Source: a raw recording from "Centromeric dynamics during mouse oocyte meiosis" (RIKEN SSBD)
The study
Confocal time-lapses of mouse oocytes in meiosis, covering SUMO, PIAS ligases, Sgo2 and PP2A at centromeres, and centromeric cohesion.

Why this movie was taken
It is one of several raw recordings of oocytes expressing SUMO-pathway constructs (UBC9, SUMO2, SUMO3), apparently made to see where these proteins are during meiosis. Nobody chose it for what it shows, so it may be uneventful. The construct is known only from the folder name, UBC9, the SUMO-conjugating enzyme. Green is probably tagged UBC9; magenta is not named and is probably H2B-mCherry (chromosomes). No drug or other treatment is stated. One panel: a maximum projection of 10 planes 2.7 µm apart, so depth is lost and objects at different heights may overlap. 15 frames, about 9.41 min apart, 0 to 131.7 min from the start of the recording; the stage at the first frame is not recorded. It is one of two recordings in its session, probably consecutive parts. Field 30 µm, 0.085 µm per pixel. Whole-field jumps are probably microscope re-centring. Smoothed, gamma 0.8, one fixed contrast per channel, so a weak channel can show mostly background; bleaching is uncorrected.

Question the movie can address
Where is the green signal relative to the magenta, and does either change in place, shape or brightness over the recording?

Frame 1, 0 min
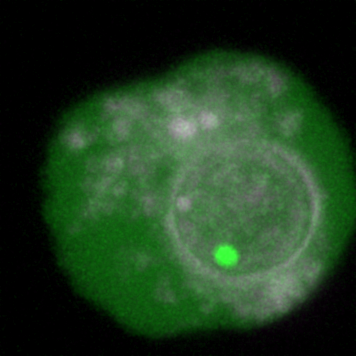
The system is a mouse oocyte held in prophase I, and what fills the field is most likely its nucleus, the germinal vesicle, not the whole cell. The body is about 26 µm across, which matches a germinal vesicle, whereas a full-grown oocyte measures about 80 µm. The dark surroundings are then cytoplasm, where tagged UBC9 is too sparse to register at this contrast.

UBC9 passes SUMO to substrate proteins, often with help from PIAS ligases. It fills the nucleoplasm and is further enriched on chromatin, up to about 1.7 times brighter where the probable H2B label is densest. SUMO itself is concentrated on the perinucleolar heterochromatin rim in such oocytes [PMC9194678], so the enzyme may sit with its substrates. It also gathers in one intense body about 2 µm wide. Mouse oocytes normally lack PML bodies [PMC9194678], so this may be another nuclear body or an aggregate caused by overexpression.

The H2B label traces a 12–13 µm ring, best read as chromatin wrapped around the nucleolus, with clumps of condensed chromatin elsewhere. This resembles the surrounded-nucleolus state of oocytes competent to resume meiosis. UBC9 signal within the ring may come from nucleoplasm above or below the nucleolus, and the projection cannot show whether the bright body touches it.

If meiosis resumes, CDK1 activity dismantles the envelope and chromosomes condense. The recording can test whether UBC9 then disperses or stays on chromosomes. For now the envelope appears intact, though its outline is lobed, and no individual chromosomes are resolved.

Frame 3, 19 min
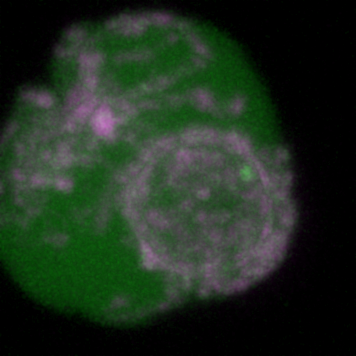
The nucleus is probably leaving prophase arrest: its chromatin is condensing and its envelope is buckling, as expected when rising CDK1 activity prepares breakdown. Little changes until 9 min. By 19 min the diffuse chromatin has drawn into distinct strands and clumps, the smooth ring around the nucleolus has become thick and patchy, and the envelope has folded into a deep cleft with chromatin along it. In other mouse oocytes, cytoskeletal forces deform the envelope before it opens, which may be happening here.

The intense UBC9 body vanishes between 9 and 19 min, leaving only a small, faint spot on the opposite side of the nucleolus. This could be a displaced remnant or a separate body. Dissolution, perhaps driven by phosphorylation, is plausible, but the body might also have left the imaged depth.

Nuclear UBC9 as a whole holds steady to 9 min, then falls by about a third by 19 min. Steady bleaching would not wait, so leakage through an envelope growing permeable is more likely; in other mouse oocytes permeability rises before visible breakdown [PMC11503394]. UBC9 still ends sharply at the nuclear edge, so the envelope is not yet open. It remains enriched on the condensing chromatin, but less strongly than before, about 1.4 times against 1.6.

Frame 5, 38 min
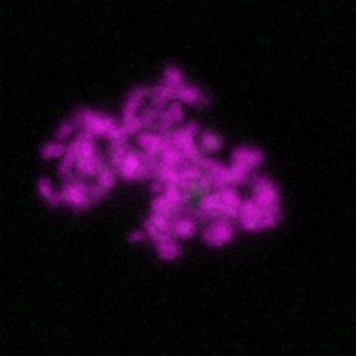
The oocyte has passed germinal vesicle breakdown and committed to meiosis I: between 19 and 28 min the envelope stops confining UBC9, and the signal away from chromatin drops more than twentyfold while the surrounding cytoplasm brightens slightly. Mixing probably explains most of this, since spreading from a 26 µm nucleus through a full-grown oocyte of about 80 µm would dilute it roughly thirtyfold; so fast a loss fits bleaching poorly, and degradation is not needed.

The nucleolus evidently disassembles too, because its chromatin ring is gone by 28 min. The chromatin gathers into a brighter mass about 20 µm wide, then by 38 min resolves into thicker, smoother bodies with gaps between them, probably condensing bivalents, some still overlapping in projection.

UBC9 does not leave the chromosomes at once. At 28 min it still outlines the whole chromatin mass, several times brighter than the cytoplasm and with scattered stronger patches, and by 38 min it has faded to about half that. A bound fraction therefore seems to come off, or bleach, more slowly than the soluble pool disperses. The small spot and a patch near the former nucleolus, perhaps UBC9 in nucleolar remnants, also fade but remain visible at 38 min. Whether any patch is centromeric cannot be told.

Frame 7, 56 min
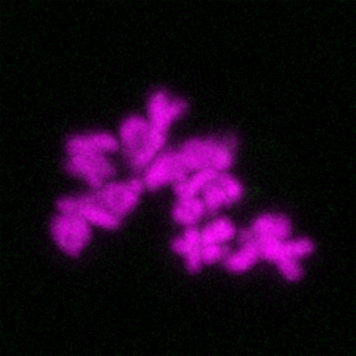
The oocyte is in early prometaphase I, packing its homologous pairs into compact bivalents and pulling them apart from one another. At 47 min many chromosomes are still merged in projection. By 56 min they have become smooth bodies with blunt arms, some cross-shaped and some rounded with a dimmer centre, as expected of homologues joined by one or more crossovers. Condensin-driven compaction probably explains this, and the brighter H2B signal fits denser chromatin rather than new histone.

The chromosomes also rearrange between 47 and 56 min, into a loose arc around a widening chromosome-free space. In other mouse oocytes, microtubules growing after envelope breakdown push chromosomes outward onto the surface of the forming spindle. That may be starting here, but microtubules are unlabelled and depth is lost.

The spot and the patch near the former nucleolus can no longer be told apart from the rest by 47 min, consistent with dispersal of a nucleolar remnant. A faint UBC9 signal still follows the chromosomes, about half its 38 min level at both 47 and 56 min, without distinct centromere-like foci. A small chromosome-bound pool therefore probably remains.

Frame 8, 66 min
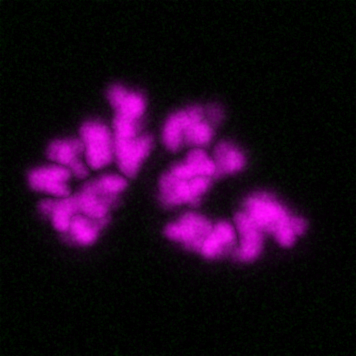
The bivalents keep spreading apart in early prometaphase I, and their loose arc opens into two neighbouring groups. The chromosomes that bridged its middle at 56 min have shifted, leaving a clear channel about 1–4 µm wide, and several bivalents on one side now stand apart as blunt bodies in a fan. The whole set also turns by about 8–10°. It is only slightly wider, about 24 µm against 22–23, so this is mostly rearrangement rather than expansion.

This is not anaphase: the oocyte is only about 40 min past envelope breakdown, whereas mouse oocytes usually separate homologues many hours later. More probably, growing microtubules and their motors are pushing bivalents outward from the forming spindle. Because depth is lost, tilting of the chromosome set could also open such a gap, and the unlabelled microtubules leave this undecided.

Compaction has slowed, with little further gain in H2B brightness. UBC9 still faintly marks the chromosomes, a little weaker than at 56 min, and no strand of it shows in the channel between them.

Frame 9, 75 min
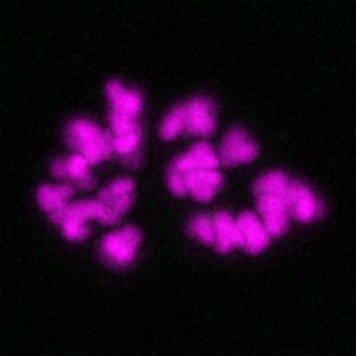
The bivalents keep resolving as separate units in early prometaphase I, while the set as a whole keeps turning. At one edge of one group, a compact bivalent about 3 µm wide now stands alone, probably freed from the overlapping cluster there at 66 min, though it could have emerged from beneath its neighbours. In the other group, a merged stretch now reads as short, blunt bodies lying side by side.

Chromosomes at opposite ends moved in opposite directions by about 1.5 µm, which fits a shared rotation of about 8°, in the same sense as in the previous interval. The forming spindle might be turning its cargo, or the oocyte may have rolled slightly. Local shifts of up to about 3 µm show that individual bivalents are also being moved, probably by microtubules.

The set stays about 24 µm wide and the two groups do not steadily part, further evidence against anaphase. UBC9 on the chromosomes is now only slightly above its surroundings but still follows their outlines.

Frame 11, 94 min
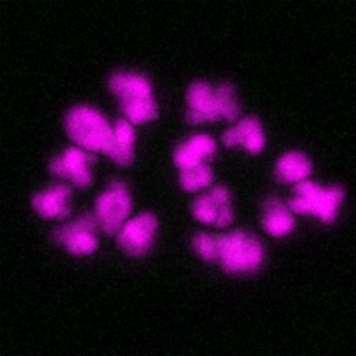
The oocyte is finishing the individualization of its bivalents in early prometaphase I, about 70 min after envelope breakdown. Roughly 18 chromosome bodies can now be told apart, close to the 20 bivalents expected in mouse. By 85 min, a merged mass at the far end of one group has resolved into separate bodies. That group's central cluster draws out from about 5 µm at 75 min to 7 and then 8 µm, becoming a chain of three bodies by 94 min. One bivalent elsewhere shows a clear cross, and another has a dimmer centre, so homologues still appear linked.

Most outer bivalents move outward, widening the set from about 24 to 26 µm, and one group now encircles an empty space. Microtubule growth and motors probably push bivalents onto the surface of a forming spindle, although flattening toward the imaging plane would look similar. The rotation does not continue.

The channel between groups has not steadily widened, so this remains unlike anaphase. UBC9 on the chromosomes keeps fading toward the detection limit. Meanwhile a weak diffuse UBC9 signal builds up in the spaces among them, where it now exceeds the cytoplasm outside the set.

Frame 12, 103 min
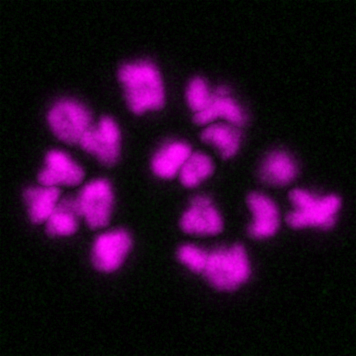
The oocyte is still spreading its bivalents in early prometaphase I, about 80 min after envelope breakdown, and now mainly across the set's short axis. That axis grows from about 17 to 20 µm, while the long axis barely changes. After a shared drift of about 1 µm is discounted, chromosomes at the two opposite edges move apart, and the outer bivalents form a looser ring. In other mouse oocytes, bivalents move over the surface of a spherical spindle and gather in a belt around it [PMC12457643]. This set may be approaching that stage, but flattening toward the imaging plane remains possible.

Individual bivalents also turn. Two stacked bodies near the middle swing side by side into the channel between groups, which narrows there but widens elsewhere. A rounded body now shows a curved profile, while a nearby cross keeps its shape, so homologues appear still joined. Microtubules probably drive these turns. UBC9 on the chromosomes is now at the detection limit, and its weak diffuse signal among them still exceeds that in the cytoplasm outside the set.

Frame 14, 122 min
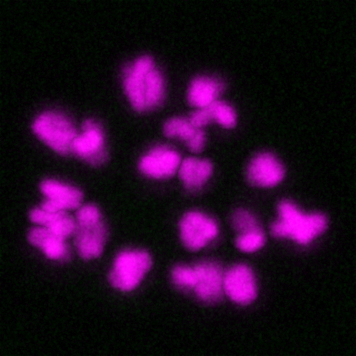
The bivalents are still being turned and repositioned in early prometaphase I, about 100 min after envelope breakdown, and the set grows rounder. From side to side it narrows from about 27 to 25 µm, while across its short direction it lengthens from about 19.5 to 21 µm, as the right-hand bivalents come inward and the topmost ones move outward. The average distance of chromosomes from their centre hardly grows, so outward spreading has nearly stopped, perhaps because the bivalents already lie around a microtubule ball, but no metaphase plate has formed.

At the left edge, separate bivalents crowd into a star-shaped cluster by 113 min, then form a stack of roughly parallel bars. A bright body also comes free from the lower cluster, bringing the count near the expected 20. The curved bivalent becomes bright at one end and dim at the other, probably tilting in depth. The topmost body shows a lengthwise seam, either paired chromosomes or two overlapping bivalents. Microtubules probably drive these turns; no sustained rotation or homologue separation appears.

Weak diffuse UBC9 now fills a rounded zone that contains the chromosomes, roughly one and a half times brighter than the cytoplasm outside. The zone probably corresponds to the forming spindle, where UBC9 may bind or simply diffuse among fewer organelles. On chromosomes it is at the detection limit.

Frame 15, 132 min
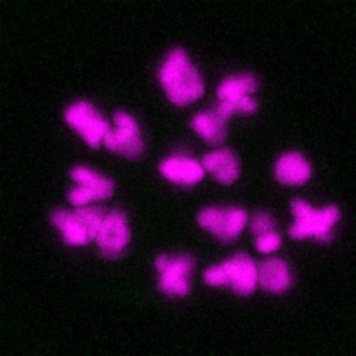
The oocyte ends the recording still in early prometaphase I, about 110 min after envelope breakdown, with its bivalents turning in place and no metaphase plate formed. The whole set shifts together by about 2.4 µm, probably drift or re-centring. Discounting that, the right-hand bivalents move inward by about 1 µm and the set stays about 21 µm across its short axis, so net outward spreading has stopped.

Turning exposes how homologues are held together. The stacked bars at the left loosen into a three-lobed body and a ring with a dim centre, while the lowest-left bivalent and the rightmost one show four arms. Crosses fit a single crossover and rings two, though tilt or overlap can imitate either. The topmost body loses its seam, so that seam probably reflected orientation or overlap.

UBC9 still fills the rounded zone around the chromosomes and is slightly brighter there and in the cytoplasm than at 122 min, perhaps through continued synthesis of the tagged protein. In this movie it is nuclear and chromatin-enriched before breakdown, lingers on chromosomes while fading, and ends as a weak diffuse pool, probably in and around the forming spindle. No centromeric foci are resolved, so weak or transient centromeric binding stays untested.

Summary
Before meiosis resumes, a mouse oocyte keeps its chromosomes inside a large nucleus, where UBC9 can attach SUMO to nuclear proteins. At 0 min the nucleus (about 26 µm) holds UBC9 in the nucleoplasm, more strongly on chromatin, and in one intense body; chromatin, probably labelled by H2B, rings the nucleolus. By 19 min the chromatin condenses, the envelope folds, the body is gone and nuclear UBC9 has dropped by about a third, probably as CDK1 activity rises and the envelope leaks. Between 19 and 28 min the envelope stops confining UBC9, whose soluble pool falls more than twentyfold, mostly by dilution into the much larger cytoplasm. A chromosome-associated fraction remains and fades over the next hour. The chromatin ring also disappears.

From 38 to 56 min the chromatin compacts into bivalents. They then spread and separate from one another while the set turns by about 8–10° in each interval from 56 to 75 min, with about 18 bodies distinguishable by 94 min, close to the 20 expected. Unlabelled microtubules probably drive this. Net spreading has stopped by 122–132 min, but bivalents keep turning, inside a rounded zone of weak diffuse UBC9. The recording ends in early prometaphase I, about 110 min after breakdown, with no metaphase plate and no visible homologue separation.

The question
The movie answers partly. UBC9, if that is the tagged protein, is nucleoplasmic at 0–19 min and enriched about 1.4–1.7 times on chromatin, with one bright body at 0–9 min. At 28 min it still marks the chromosomes, several times brighter than the cytoplasm; this halves by 38 min and again by 47 min, then fades to the detection limit by about 100 min. A spot and a patch near the former nucleolus remain at 38 min and are not distinguishable at 47 min. Diffuse UBC9 rises slowly from 47 to 132 min, most among the chromosomes. The chromosomes change from a perinucleolar ring (0 min) to brighter, compact bivalents (56 min onward) that spread and turn through 132 min. Nuclear and chromatin localization before breakdown and dispersal afterwards are clear. Centromeric UBC9 is not settled: centromeres are unmarked, and bleaching, coarse z-sampling and slight spillover from the H2B channel limit the reading of the last, faintest signal.

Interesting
1. The UBC9 body disappears by 19 min, while the nuclear edge still holds UBC9. Mitotic kinases may dissolve it. Bodies also vanish at this stage in a second UBC9 oocyte of the set, which makes loss by depth alone less likely. Its identity is open: mouse oocytes normally lack PML bodies [PMC9194678], leaving another nuclear body or an overexpression condensate. Test with endogenous tagging, SC35 and SUMO co-labelling, full-depth imaging and CDK1 inhibition.

2. UBC9 outlasts envelope breakdown on the chromosomes and, until 38 min, near the former nucleolus. Substrates or SUMO on chromatin may retain it. The early retention is secure, because it fades while H2B brightens and the second oocyte shows the same; whether it unbinds or bleaches is not. Test with a nucleolar marker, photobleaching recovery and a catalytically inactive UBC9.

3. Diffuse UBC9 gathers in a rounded zone containing the bivalents by 113–132 min. This may be the forming spindle, entered because organelles are excluded or because UBC9 binds there. The zone is measurable but faint, and its identity is a guess. Test with tubulin labelling, nocodazole and an inert fluorescent protein as control.

4. Bivalents take cross-like and ring-like shapes, and the rightmost cross persists from 94 to 132 min while others change profile. Shape may report crossover number, and the changes may reflect turning by microtubules. Persistence is clear; the crossover reading is moderate because projection can imitate both shapes. Test with finer z-stacks, centromere labels and chiasma counts in spreads.

